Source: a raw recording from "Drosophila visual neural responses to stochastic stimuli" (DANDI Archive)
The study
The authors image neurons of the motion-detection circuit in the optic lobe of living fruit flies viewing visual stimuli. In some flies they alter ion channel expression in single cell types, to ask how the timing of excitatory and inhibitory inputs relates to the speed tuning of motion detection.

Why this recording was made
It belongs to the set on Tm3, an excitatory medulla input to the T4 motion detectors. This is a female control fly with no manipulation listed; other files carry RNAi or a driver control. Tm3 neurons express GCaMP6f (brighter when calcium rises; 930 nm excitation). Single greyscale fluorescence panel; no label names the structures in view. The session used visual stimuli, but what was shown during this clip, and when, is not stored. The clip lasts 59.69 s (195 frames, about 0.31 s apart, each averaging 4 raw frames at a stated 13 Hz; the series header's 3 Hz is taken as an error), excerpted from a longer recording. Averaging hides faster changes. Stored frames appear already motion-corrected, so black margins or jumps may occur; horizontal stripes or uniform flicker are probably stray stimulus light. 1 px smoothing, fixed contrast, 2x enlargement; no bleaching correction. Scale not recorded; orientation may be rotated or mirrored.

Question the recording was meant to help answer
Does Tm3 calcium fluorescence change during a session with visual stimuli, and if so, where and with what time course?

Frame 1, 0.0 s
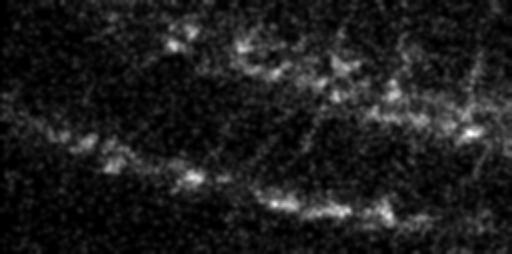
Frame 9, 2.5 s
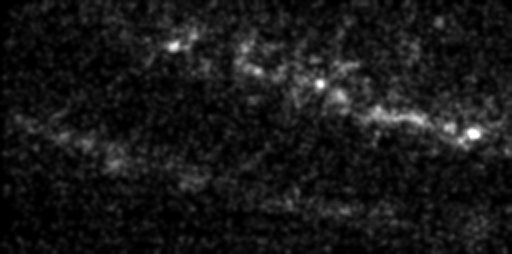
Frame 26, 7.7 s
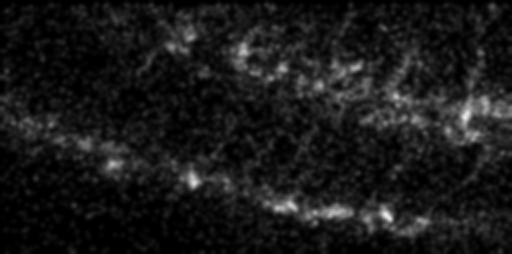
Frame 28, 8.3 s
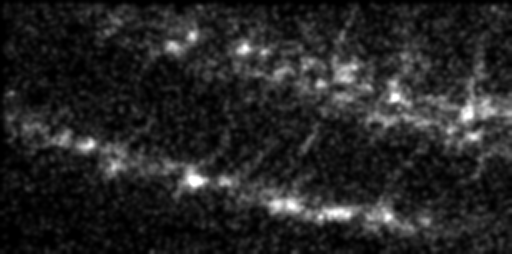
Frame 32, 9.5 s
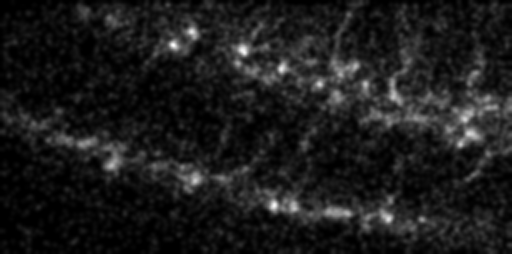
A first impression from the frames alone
Inner-edge structures carry a sustained signal of opposite sign to the Tm3 arbors on the slow cycle. Seen: in all six low phases the inner strip and spots stay bright and steady while the thin stratum and outer clumps are dim; they lose signal in active phases. They rise around the end burst but stay high after the other arbors decay, so one switch may give a transient signal in one set and a sustained signal in the other. The layer is unidentified. From known anatomy a deeper outer-medulla Tm3 arbor (about M4/M5) is possible; another labelled cell type is equally open. Suppression by a fluctuating image, or a sustained response to steady light, could produce it. A depth shift locked to the cycle is not fully excluded.

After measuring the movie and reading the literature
Some edge spots dim as other arbors brighten
In one fly recording labelled as a single visual cell type (Tm3), a row of spots along one edge dimmed by about 10 to 18% in each of six testable active phases while most labelled structures brightened, perhaps because those spots belong to another cell type, but this was not clearly repeated in five other flies.

What could not be tested comes first. No calcium-independent marker, single-cell label, driver pattern, depth stack or stimulus log is available, so the cause is open, and replication is mostly negative.

Most labelled structures brighten together in active phases, as expected of an ON cell such as Tm3 (the stimulus is inferred). In the main movie a row of compact spots at the inner edge of the broad stratum does the reverse. With raw discs and no background subtraction, 10 of 63 spots dim in both halves, by 10-18%. In each of six testable active runs at least 9 of the 10 are dimmer than in the flanking quiet runs. Seven of the 10 follow the edge, one lies just inside and two lie well outside. A mask defined on the first half kept negative correlations of -0.30 to -0.43 in its six main patches in the second half, though small patches did not. The strip returned to nearly the same level in six of six full quiet phases. In four of four scorable events the spots recovered before the ON arbors had fallen. The first reader's description therefore holds in this recording.

The opposition is seen only on the slow cycle. Within active phases raw correlation with the outer arbors is positive, and an apparent lead of the strip does not beat a shuffle test.

In other flies the same raw test gives 2 of 48 spots in one control, 0 of 59 in another with a strong cycle, 0 of 60 in the slowpoke-RNAi fly, and 0 of 72 and 0 of 48 in two movies with little cycle. My earlier claim of two repeats relied on factorisation, which produces the same falling component from synthetic data without inversion; I withdraw it.

Averaging four raw frames and taking a 60 s excerpt could hide fast anticorrelation and limits the count to about six cycles, but would not by itself create opposite slow changes in neighbouring spots. A single optical plane can: cycle-locked depth movement would change which structures are in focus. Lateral displacement is at most 0.2 half-resolution px, but strip brightness does correlate weakly with vertical shift (0.37 quiet, 0.21 active), and somata in another fly change 1.3-fold with shifts up to 0.7 px.

I favour a second labelled cell type with inverted calcium (about 55%), L1 being the best-known candidate: its terminals give inverted, sustained responses (PMC8967382). Depth movement is about 20%, suppressed Tm3 columns 10% and a Tm3 compartment 7%. What is left as new is one fly's edge spots of unproven identity. The practical caution, for this recording only, is that regions drawn over the inner edge would mix two signals.

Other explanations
1. Axial movement locked to the cycle, about 20% (raised). For: strip brightness correlates with vertical shift (r 0.37 and 0.21); absence in other flies would fit; no marker. Somata in rec_15983416 change 1.28-1.35-fold with apparent shifts up to 0.7 px, so cycle-locked movement or light is possible in this preparation. Against: lateral displacement at most 0.2 px in the main movie; adjacent structures change oppositely; fixed plateau level.
2. Subset of Tm3 cells or columns suppressed, e.g. by surround, about 10%. For: 2 of 10 spots lie far outside the edge, near neurites. Against: seven of 10 follow one depth across the field.
3. A Tm3 compartment of opposite sign (deeper M4/M5 arbor), about 7%. For: Tm3 has M5 collaterals (PMC5435463). Against: no cell is resolved through both; 0 of 59 spots in a control with a strong cycle.
4. Another off-target type than L1 (L5, Mi9, L3 and others): inside the 55%, not separable.
5. Stray light, saturation, display scaling: about 3%; no sign of it in the main movie.
About 5% is left for causes not listed.

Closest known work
Nearest: PMC8967382 (opened by passages). L1 axon terminals with GCaMP6f respond negatively to contrast increments and have a sustained component negatively correlated with luminance. Same: inverted, sustained calcium in a cell that ends in the outer medulla. Differs: identified L1 driver and luminance steps. Left as new: only that a Tm3-labelled recording contains edge spots with such a time course, in one fly; identity unproven.
PMC6823504 (opened): stochastic full-field stimulus at about 13 Hz imaging in Mi1; OFF glutamate signals consistent with L1. Neighbouring circuit, other sensors; no such strip in the passages read.
PMC8371135 (opened): calcium decreases to ON become visible in OFF-pathway T5 inputs when baseline is raised. Same principle, other cells.
PMC5435463 (opened): Tm3 collaterals in M1 and M5. Anatomy only.
PMC13211874 (opened): C2/C3 are ON-selective, so a poor match.

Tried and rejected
Two-component factorisation as evidence of inversion or replication: rejected, because synthetic data with no inversion give the same result. Surround-subtracted spot counts (15 of 63, 11 of 48): replaced by raw discs (10 of 63, 2 of 48). Raw pixels picked by component share were 1.00, 1.09 and 1.81 in rec_15983416, rec_15982275 and rec_15982188, against replication. A strip signal that leads the ON arbors within active phases: not beyond shuffle, p 0.28 and 0.16. Frame-by-frame anticorrelation: not shown. Saturation, repeated frames and background light. All ten searches used; no report found of inverted spots in a Tm3 line.

